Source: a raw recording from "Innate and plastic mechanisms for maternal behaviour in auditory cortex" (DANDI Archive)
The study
Isolated mouse pups emit ultrasonic distress calls, and virgin females can learn to retrieve them while co-housed with a mother and litter. The authors imaged calcium in excitatory or inhibitory auditory cortex neurons of female mice during pure tones, pup calls, and calls morphed in tempo, to ask how much sensitivity to calls is innate and how experience and oxytocin shape it.

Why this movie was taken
It is one of many recordings made to compare responses across animals and sounds, not selected for what it shows. It shows the left auditory cortex in vivo of mouse EV17, a pup-experienced (co-housed) virgin female, C57BL/6. One grey panel shows a calcium indicator (type not recorded) in excitatory neurons; a cell brightens as calcium rises with firing. Pup calls with changed inter-syllable intervals were played, but sound times are not stored. The excerpt is raw frames 819-1052 of 1220, about 0.26 s apart, 59.14 s in all, with time counted from the clip start. Each frame is a 3-frame running mean (0.8 s), lightly smoothed, with fixed contrast and gamma 0.7. No motion or bleaching correction; scale not recorded; the picture may be rotated or mirrored.

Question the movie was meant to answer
Do excitatory neurons in this field change in calcium signal while morphed pup calls are played, and if so which cells and when?

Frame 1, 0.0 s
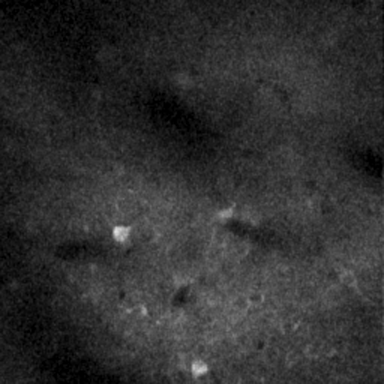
Excitatory neurons of the left auditory cortex carry a calcium indicator here, in a virgin female that has lived with a mother and pups. When sound drives such a neuron to spike, voltage-gated channels admit calcium, the indicator brightens within a fraction of a second, and the signal fades over about a second or more as pumps and buffers clear the calcium. Inhibitory neurons, unlabelled here, normally limit which excitatory cells fire and for how long. The experiment asks whether these cells follow pup calls whose syllable spacing has been altered, since tempo helps define a call and co-housing may widen the range that neurons accept.

At the start, the population looks mostly quiet or dim: a diffuse haze of labelled dendrites and axons fills the tissue, and few somata stand out from it. Two compact cell bodies are bright, one with a short corner that is probably the base of a dendrite, and a third, dimmer cell lies beside a dark band. The dark bands and patches are probably blood vessels, or their shadows, which exclude the indicator. The brightest soma has no dark nucleus, so it may be strongly expressing or indicator-filled rather than firing; one frame cannot separate these, and only a rise and fall would show activity.

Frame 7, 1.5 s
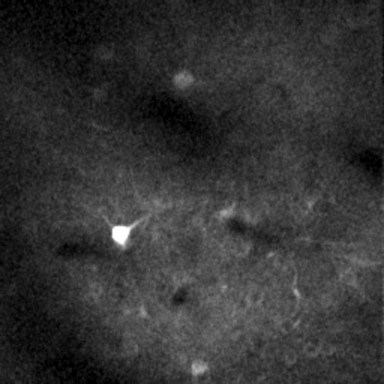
The brightest neuron has just fired, probably a burst of spikes, and calcium has flooded its soma and proximal dendrites. It dims slightly at first, then from about 0.8 s surges to the display ceiling within half a second, so its true peak is hidden. Two dendrites become clear as it does, probably because back-propagating spikes open calcium channels along them. This answers the earlier doubt: the cell is active, though it may also express strongly.

A second soma, beside the large dark patch, rises over the same second to about three times its starting signal, so it probably fires too. A thin neurite on the far side of the field also becomes visible. The haze brightens by about a fifth near the bright neuron and by less than a tenth farther away; neuropil signal pools the axons and dendrites of many cells (PMC5519560), so local input may be arriving. The other bright soma dims instead, so somatic activity is sparse rather than population-wide. A small focus shift could help reveal the fine processes, but hardly explains rises this large in two somata. Their near-coincidence suggests shared input, possibly a call, but without sound times spontaneous firing remains possible.

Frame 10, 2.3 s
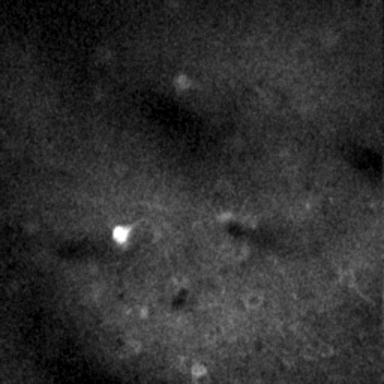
The two neurons that just fired are beginning to clear calcium, while the brain probably also shifts slightly along the depth axis. The saturated core of the bright neuron's soma shrinks by about half over 0.8 s, and the soma beside the large dark patch loses about a third of its signal, a smooth fall that pumps and buffers would produce.

Clearance does not account for everything. The bright soma changes from a triangle to a rounder, notched outline, which falling calcium alone would not do. One of its dendrites disappears and the other fades; thin dendrites may clear first, since their high surface-to-volume ratio speeds extrusion, but a moved plane would also hide them. The far-side neurite vanishes, the small dark vessel profile lengthens, and a ring-shaped cell becomes clearer, its indicator apparently filling the cytoplasm around a dark nucleus. The haze near the bright neuron falls back to its starting level, as either brief neuropil activity or a depth shift would allow. No new cell clearly fires here.

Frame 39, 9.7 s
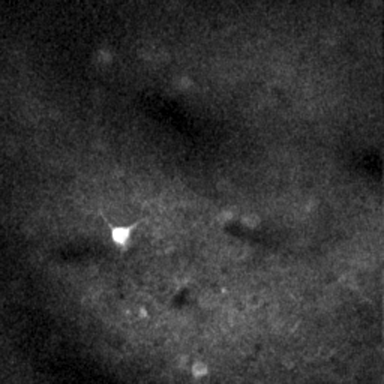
The brightest excitatory neuron completes one calcium cycle and starts another. Its soma falls from the display ceiling to a dim, rounded body by about 7 s, with small upturns near 5 and 8 s, then climbs from a low at 9.0 s back to the ceiling by 9.7 s, with two dendrites and a short third process visible. Below the ceiling its excess signal halves in roughly a second, and ring-shaped neighbours remain visible at both 3.6 s and 8.4 s, so defocus alone does not explain the decline. In other mouse cortex, GCaMP6s half-decay times average from about 0.5 to 1.8 s (PMC4177405), so a slow indicator could account for this pace, though sparse late spikes may prolong it and cause the upturns.

The soma beside the large dark patch falls back by about 4 s with a similar half-time, which supports firing rather than focus in both cells. A dimmer soma nearby brightens by 4.9 s and lingers without a clear decay, more like a change of plane. The new rise is probably another burst, although ring cells fade as it appears, so a focus shift may sharpen the dendrites. The soma beside the dark patch does not rise with it this time, so the two are not locked together; whether calls drive either is unknown.

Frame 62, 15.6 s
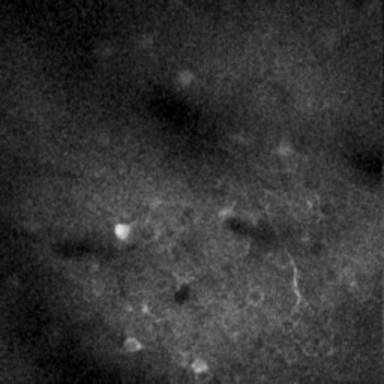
The brightest excitatory neuron takes on calcium in two steps, and the soma beside the large dark patch fires between them. The bright soma is fully at the display ceiling near 10 s, but its saturated core shrinks to about a fifth by 12.5 s, so clearance is under way. It then refills by 13.3 s, with both dendrites visible and one showing a branch, before leaving the ceiling by 14.6 s. A second burst near 13 s probably topped up the load, though better focus may contribute: the haze brightens by about a fifth and the dark vessel near the field's middle blurs at the same moment.

The soma beside the large dark patch triples between 10.0 and 11.0 s and loses most of the gain by 12.5 s. The bright neuron is dimming then, so this is unlikely to be one movement or one shared input, although a faint structure near it sharpens too.

A ring-shaped neuron with a dark nucleus near the field's edge emerges by 12.8 s, peaks near 13.3 s, nearly vanishes at 14.6 s and returns at 15.6 s. The bright soma nearest it also dips near 14.5 s, so depth movement probably explains much of this. At 15.6 s a long, thin neurite and a distant soma appear as the haze lifts again; local calcium entry or a focus shift could do this. Most somata show no clear transient.

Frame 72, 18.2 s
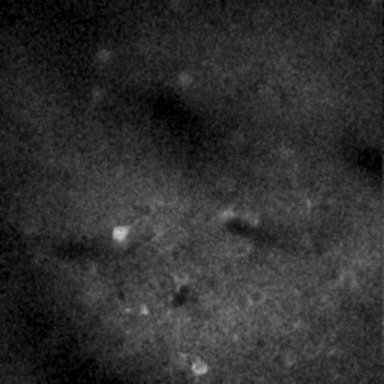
The brightest excitatory neuron is clearing calcium from its second load, but not smoothly. Its soma brightens again by about 40% to a peak at 16.4 s, then dims, most clearly by 18.2 s. A few late spikes may have topped up the calcium, or the soma may have moved through the imaging plane; the haze around it was bright too, peaking near 15.9 s before the soma did. One straight dendrite grows easier to follow as the soma dims, which falling calcium alone would not produce, so movement contributes.

The ring-shaped neuron near the field's edge fades sharply by 16.4 s, keeps a dim outline until about 17 s and is then lost. Part of that may be genuine decay of a brief transient. However, the long neurite and a distant triangular soma also fade over this interval, while two dim somata emerge on the opposite side of the field. This exchange fits a shifting or tilting plane better than coordinated firing. No new cell shows a clear burst.

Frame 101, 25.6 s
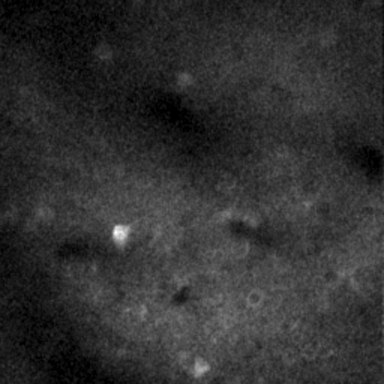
The brightest excitatory neuron finishes clearing its earlier load and then takes on a smaller one. Its soma dims until about 23 s, apart from a slight upturn near 21.5 s, then climbs to about three times that low between 24 and 25.3 s and is already easing by 25.6 s. This rise takes longer than the earlier ones and barely touches the display ceiling, so it probably reflects fewer or more spread-out spikes. The rises so far, near 1, 9, 13, 16 and 25 s, are unevenly spaced, so they suggest no simple rhythm; without sound times, they cannot be tied to calls.

The soma now shows a dimmer core within a brighter rim, perhaps a nucleus that excludes indicator, which weakens the first note's suggestion of an indicator-filled cell. A focus shift probably contributes: its outline changes, a dim soma toward the near edge of the field emerges over the same second, and a ring-shaped cell beyond the small dark vessel profile sharpens at 25.6 s. Two small bright bodies on that vessel's other side fade, by decay or defocus. The soma beside the large dark patch stays low, and activity still looks sparse.

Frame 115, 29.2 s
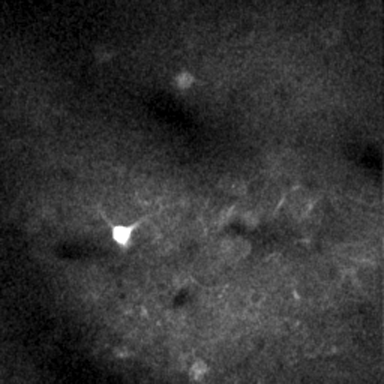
The brightest excitatory neuron clears a small calcium load, then takes on a much larger one, most likely from a new burst of spikes. Its soma dims smoothly from 25.6 to 28.2 s, at much the same pace as its earlier recoveries, so a modest burst near 25 s fits better than a focus change alone. It then rises from 28.4 s and reaches the display ceiling by 28.9-29.2 s, with two dendrites visible.

The soma beside the large dark patch starts first: it is brightening by 27.9 s, about half a second before the bright neuron, and has tripled by 28.9 s. The haze then lifts by about a fifth and fine neurites appear across the far side at 29.2 s. Shared input could excite both cells, but the ring-shaped cell fades and the triangular soma becomes dimmer and rounder, so the plane has probably moved too. Near 1 s the two rose together, whereas near 10 s the second soma lagged by about a second. Perhaps the mouse twitches or becomes aroused: in mouse auditory cortex, brief whisker and body twitches accompany changed firing in some excitatory cells, and sounds can trigger similar twitches (PMC13326863). Most other somata show no clear transient.

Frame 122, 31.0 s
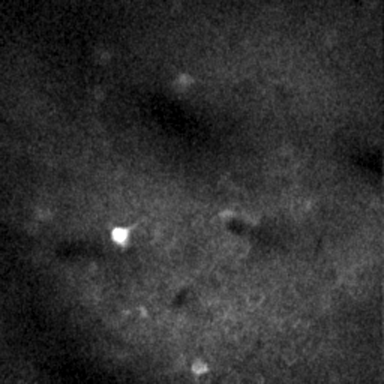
The brightest excitatory neuron begins to clear its new calcium load while the brain probably settles back to a different depth. Its saturated core is largest near 29.7 s and has halved by 31.0 s, and the soma changes from a triangle to a smaller, rounder body. One dendrite is lost by about 30.2 s and the other shortens. Faster calcium extrusion from thin processes could contribute, yet the far-side neurites fade over the same second and the cell beside the dark band becomes more compact, so movement is likely too. The same sequence followed the rise near 1 s, which strengthens the idea that brain movement and this neuron's bursts sometimes coincide, though not that one causes the other.

The soma beside the large dark patch loses about 40% of its signal over this interval, as expected when it clears its own load. Two other bodies light up briefly. A faint soma near the field's edge rises from 29.2 s, peaks near 30.0 s and is clearly dimmer by 31.0 s, and a small body against the dark vessel peaks near 30.0-30.2 s and is almost gone a second later. Short bursts could explain both, but with the plane shifting this is weak evidence of firing. No population-wide somatic response appears.

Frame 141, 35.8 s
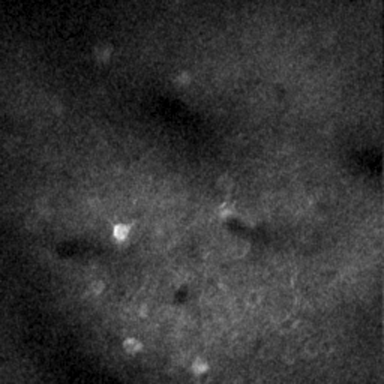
The brightest excitatory neuron clears its large calcium load over about 4 s, then brightens abruptly. Its soma leaves the display ceiling and becomes a dim, rounded body by 35.1 s, repeating the slow recovery seen after its earlier loads. By 35.8 s it is brighter again, with a strong rim, a dimmer core and two dendrites.

A second neuron, near the field's edge, appears in the same 0.7 s from almost nothing, with indicator around darker patches that probably include its nucleus. New bursts could explain both, perhaps through shared input. However, two dim somata elsewhere also emerge and the vessel-side cell gains fine processes, so a focus shift probably explains part of the change. Focus also seems to wander earlier: a far-side ring cell with a process is clear at 31.7-33.3 s, then fades. Whether the new brightness lasts and decays slowly will help separate firing from movement. Most labelled cells still show no clear transient.

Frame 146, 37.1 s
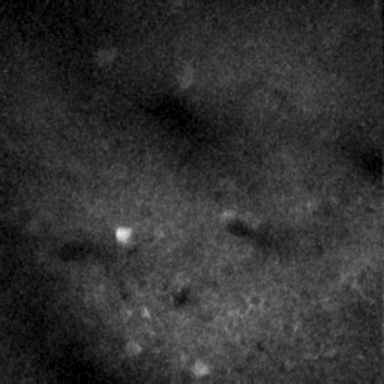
The two neurons that brightened at 35.8 s do not hold their signal, so movement of the brain through the imaging plane probably explains much of that rise. The brightest neuron reaches the display ceiling by about 36.4 s with one clear dendrite, then dims and loses the dendrite by 37.1 s. The ring-shaped neuron near the field's edge peaks at 36.1-36.4 s and is faint by 37.1 s. The brightest cell's earlier loads took 4-5 s to clear, so a drop within about 0.7 s is too quick for calcium pumping alone.

Other structures shift too: the vessel-side cell loses its fine processes, a small dark profile, perhaps a capillary, appears and lengthens, and a soma near the edge neuron dims and recovers while that neuron peaks. Still, the brightest soma remains brighter than at 35.1 s, so a modest burst may have added calcium. Shared input to the pair now looks less likely, and no population response appears.

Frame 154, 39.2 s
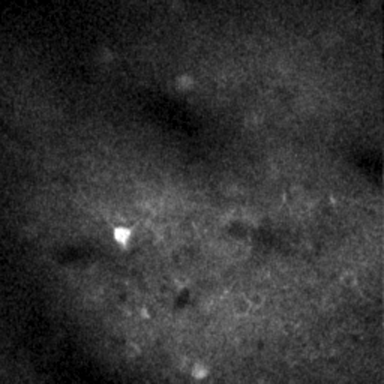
The brightest excitatory neuron lets its calcium fall a little further, then probably fires another burst as the neuropil around it brightens strongly. Its soma dims gradually to a rounded body by 38.7 s, begins to rise by 38.9 s and is at the display ceiling over part of the soma by 39.2 s, with two dendrites and a tapering third process. The slow dimming before the rise leaves room for a modest real calcium load at 35.8 s, alongside the movement proposed earlier.

The soma beside the large dark patch again moves first, doubling between 38.1 and 38.9 s. The haze near the bright neuron then rises by almost half within about half a second, but by only about a tenth farther away. Such signal pools axons and dendrites of many cells (PMC5519560), so it is best read as local neuropil activity. The brain shifts as well: the soma turns triangular, the dark vessel near the field's middle blurs, and fine neurites and ring-shaped cells sharpen on the far side. The shift near 36 s changed the scene at least as much but lifted the haze far less, so movement alone is a poor explanation. Arousal with body movement, or a call, could drive both. Few somata besides these two show a clear transient.

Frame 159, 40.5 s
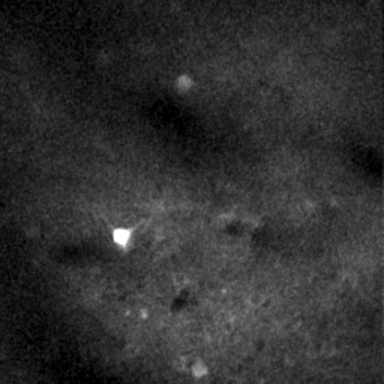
The brightest excitatory neuron adds to its calcium load and holds it, which favours a real burst over a focus change. Its soma still has slightly dimmer patches at 39.2 s, fills to the display ceiling by 39.4-39.7 s and stays there through 40.5 s, so later spikes cannot be told from slow clearance. Both dendrites persist, one becoming crisper near 40.2 s, perhaps as calcium from back-propagating spikes lingers in them.

The haze around the neuron peaks at 39.4 s, more than half above its level before the burst, and loses over half of that gain within 0.8 s. The neuropil event is therefore brief, while the somatic load lasts.

The soma beside the large dark patch now climbs further, to nearly twice its 39.2 s level by 40.2 s, about a second after the bright neuron's rise. A dim soma close to it does not brighten, so a burst is more likely than better focus. The plane still drifts: far-side neurites fade after 39.7 s, a ring-shaped cell clears and then weakens, and the small vessel profile lengthens. After 1 and 29 s, similar shifts came with a rounder soma and lost dendrites; here the triangular soma and dendrites remain, so depth and brightness are partly separable.

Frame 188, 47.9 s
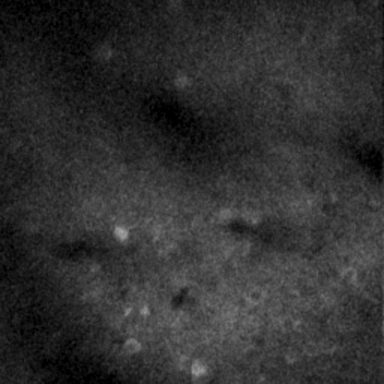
The brightest excitatory neuron clears its large calcium load over several seconds, with no sign of another burst. Its soma stays near the display ceiling until about 43 s, keeps only a saturated core at 44.0 s, and falls to a dim body by 47.9 s. One dendrite is nearly gone by 41.7 s and the other by 43.0 s. The plane shifts early, as the small vessel profile lengthens and the soma rounds, but the vessel then changes little while the soma keeps dimming, with a half-time of about a second once off the ceiling, so pumps and buffers lowering calcium are the best explanation for the later fall. The soma beside the large dark patch also dims gradually from its peak near 40 s, as expected after a burst of its own.

A small body against the dark vessel appears from almost nothing at 43.3 s, peaks at 44.0 s and is gone by 45.1 s. Its neighbour across the vessel sharpens but brightens by less than a fifth, so a brief burst is likelier than focus alone. In a tone recording of this same field a body in this place flares more strongly, consistent with a neuron that can fire. A rim-labelled cell emerging at 47.9 s is uncertain. Most somata stay quiet.

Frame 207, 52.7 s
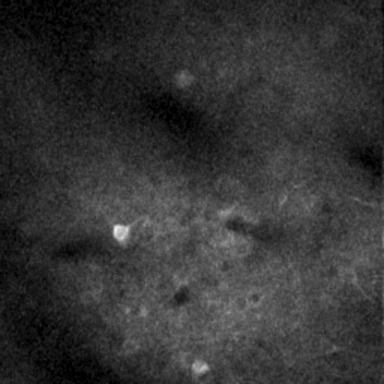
The brightest excitatory neuron rests for about 4 s with its calcium low, then probably begins another burst. Its soma only flickers through 52.5 s, then brightens sharply by 52.7 s, with one dendrite clearly visible and a second faintly so. Its rim is brighter than its core, as expected if the indicator fills the cytoplasm but is largely kept out of the nucleus. This further weakens the first note's idea of an indicator-filled cell.

The soma beside the large dark patch again starts about half a second earlier: it is rising from 52.0 s and has doubled by 52.7 s. The haze near the bright neuron lifts by about a quarter at 52.7 s and far-side neurites sharpen. The same early rise in this soma preceded the bursts near 29 and 39 s. A network event recruiting both cells, arousal with movement, or a call remains plausible, but a plane that shifts just beforehand could also produce the lead. Only a slow decay would confirm the burst.

Earlier, the other bright soma brightens briefly near 50.2 s. Ring-shaped cells beside the small vessel sharpen at 48.6 s and are nearly lost by 49.4 s, while the rim-labelled cell seen at 47.9 s fades by 51.2 s; drift explains these better than firing.

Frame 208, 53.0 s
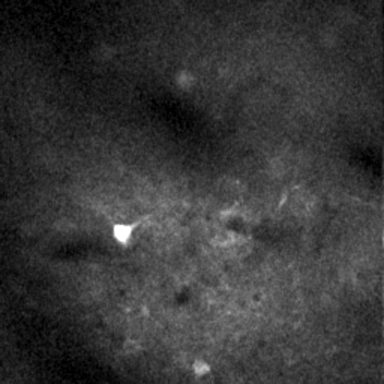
The brightest excitatory neuron's calcium keeps climbing, which makes a new burst of spikes the best explanation for the rise that began at 52.7 s. In about a quarter of a second its soma goes from a bright rim around a dimmer core to the display ceiling throughout. Saturation now hides both the true peak and any nuclear exclusion. The dendrite toward the small vessel brightens and thickens at its base, as expected if back-propagating spikes open calcium channels there, though better focus could add to this. The second dendrite stays faint.

The neuropil joins in. The haze near the bright neuron is now more than two fifths above its level at 52.2 s, and rises by about a sixth elsewhere, much like the brief surge near 39 s. The tissue flanking the dark vessel brightens with it. The brain is still shifting: several far-side neurites fade while one short neurite sharpens. The neuron brightens as those neurites are lost, so its signal is not simply tracking theirs. The soma beside the large dark patch barely changes in this step. Slow decay remains the decisive test for the neuron; apart from the neuropil and this cell, no new somatic burst is clear.

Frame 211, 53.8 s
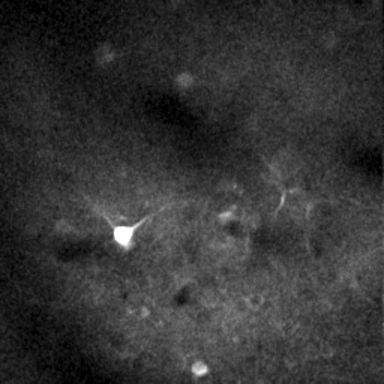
The brightest excitatory neuron keeps a large calcium load and shows it further along its dendrites. Its soma stays at the display ceiling, so a further rise there cannot be measured. The second dendrite, barely visible at 53.0 s, is clear by 53.3 s, and by 53.8 s both are crisp and can be followed further from the soma. Continued spiking that propagates back into the dendrites could produce this, much as near 40 s, although the soma also broadens, so the plane is probably cutting the cell at a better level. The haze around the neuron peaks near 53.2 s and is already dimming, so a general rise in neuropil activity is not what reveals the dendrites by 53.8 s.

The other bright soma, quiet until now, brightens by about two fifths over this interval, on top of a smaller rise since 52.5 s. It may have begun to fire. However, the vessel-side cell and a dim soma near the large dark patch brighten too, so a new plane may favour all three. Movement is also evident in a branched far-side neurite that sharpens, a small ring-shaped cell that becomes clearer, and one flank of the dark vessel that loses its brightness. The soma beside the large dark patch stays steady.

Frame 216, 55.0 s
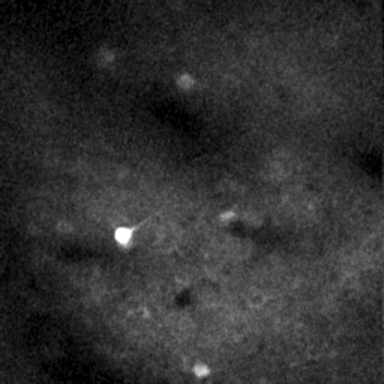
The brightest excitatory neuron keeps a large calcium load in its soma while its dendrites lose most of their signal. The soma has now stayed at the display ceiling for about 2 s, unlike the brief brightening near 36 s, which makes a real burst more secure, although saturation still hides when clearance begins.

One dendrite is almost lost by about 54.5 s. The other fades too, but its base looks crisper again at 55.0 s, which falling calcium alone would not produce. Faster extrusion from thin processes may contribute, but the soma also rounds, the branched far-side neurite fades away, and the dark profile beside the vessel-side cell lengthens. The brain is therefore probably settling to another depth, as it did after the rises near 1 and 29 s.

The soma beside the large dark patch gains about half again by 54.8 s, then eases by 55.0 s. A dim soma near it holds steady over the same second, so modest firing is likelier than focus. The other bright soma peaks at 54.0 s, nearly twice its level at 52.5 s, and stays well above that level. More than one excitatory cell may therefore be active after this burst, though the new plane could sustain part of the second signal. A small ring-shaped cell persists.

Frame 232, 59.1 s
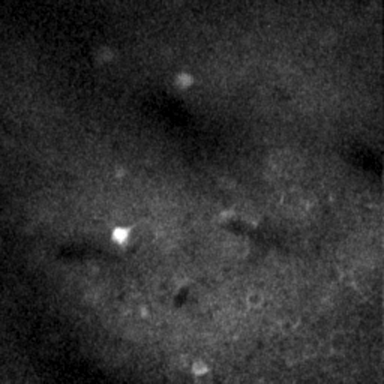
The soma beside the large dark patch takes on its largest calcium load of the clip while the brightest neuron is clearing its own. It more than doubles between 55.6 and 57.1 s, shows a fine process, drops by over a third within a second, and is still about three times its level before 52 s when the clip ends. A dim soma nearby stays nearly constant, and when the same process was visible near 13 s the soma was less than half as bright, so calcium entry explains this better than a depth shift. A far-side neurite sharpens and the haze lifts slightly, so some movement or neuropil activity accompanies it.

The brightest neuron does not rise with it, so the two cells can fire separately. Its soma leaves the display ceiling gradually and shows a mottled, dimmer interior by 57.9-58.1 s, about 5 s after its rise, passing the slow-decay test for the burst at 52.7-53.0 s. It then brightens by over a third by 58.9 s, probably from further spikes, or from better focus; the clip ends before decay can tell. The other bright soma holds its raised signal until about 57.3 s, then loses almost half of it by 59.1 s while the vessel-side cell dims too, by decay or defocus.

Overall, two neurons fire repeatedly; without sound times, their bursts cannot be linked to calls.

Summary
When excitatory neurons spike, calcium enters and the indicator brightens. Pumps and buffers then dim it, and unlabelled inhibitory neurons normally help keep firing sparse. Here two neurons stand out. The brightest takes on large calcium loads near 1, 9.5, 29, 39 and 53 s, each rising within about a second and clearing over several seconds, with a top-up near 13 s. Smaller rises near 16 and 25 s are probably modest bursts; the one near 36 s is less secure, because the imaging plane was moving. It clears again after 53 s, but brightens by over a third near 58.5-59 s, as the clip ends.

The soma beside the large dark patch has its own transients, peaking near 1.5, 11, 29, 40, 55 and, largest, 57 s. It sometimes rises with the bright neuron and sometimes alone. The diffuse neuropil brightens sharply but briefly around the bright neuron near 39 and 53 s, and weakly at other times. The other bright soma nearly doubles after 53 s. Ring-shaped cells and fine neurites come and go, mostly because the brain shifts in depth. Most somata show no clear transient.

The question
The movie answers this partly. At least two excitatory neurons change their calcium while calls were reportedly being played. The bright neuron's rises at 0.8-1.5, 9.0-9.7, 28.4-29.2, 38.7-39.4 and 52.5-53.0 s, each followed by slow decay, are the best evidence. The soma beside the dark patch is next: at 10-11, 39-40 and 56-57 s it rises two- to threefold while a dim soma close by does not. A small body against the dark vessel, bright at 43.3-44.8 s, probably fires briefly, and the other bright soma may fire from 53 to 57 s. The ring-shaped cell near the field's edge, clear at 35.8 s and faint by 37.1 s, probably reflects movement at least in part. Without sound times, no rise can be linked to a call or its tempo, and one animal cannot show an effect of pup experience.

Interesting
1. Before three bursts of the bright neuron (near 29, 39 and 53 s), the soma beside the dark patch begins to rise about half a second earlier, yet near 10-11 s it follows, and near 57 s it fires alone. They may receive overlapping but separate input. Confidence is low to moderate, with so few events and a plane that often shifts at the same time. Faster volumetric imaging with sound times would test it.

2. The neuropil surges near 39 and 53 s coincide with bursts and apparent brain shifts. A call, or a twitch with arousal, could drive all three: in mouse auditory cortex, twitches accompany changed firing in some excitatory cells, and sounds can trigger twitches (PMC13326863). The shift near 36 s lifted the haze much less, so I am fairly confident that movement alone is not the cause. Pupil and body tracking, a calcium-independent second label and silent trials would separate the rest.

3. Below the display ceiling, the bright neuron's excess signal halves in about 0.8 to 1.7 s, within the range reported for GCaMP6s (PMC4177405), although the indicator here is not recorded. The long 4-5 s recoveries may therefore reflect slow indicator kinetics after large loads as much as prolonged spiking. I am confident of the slow decay, not its cause. Cell-attached recording during imaging would test it.

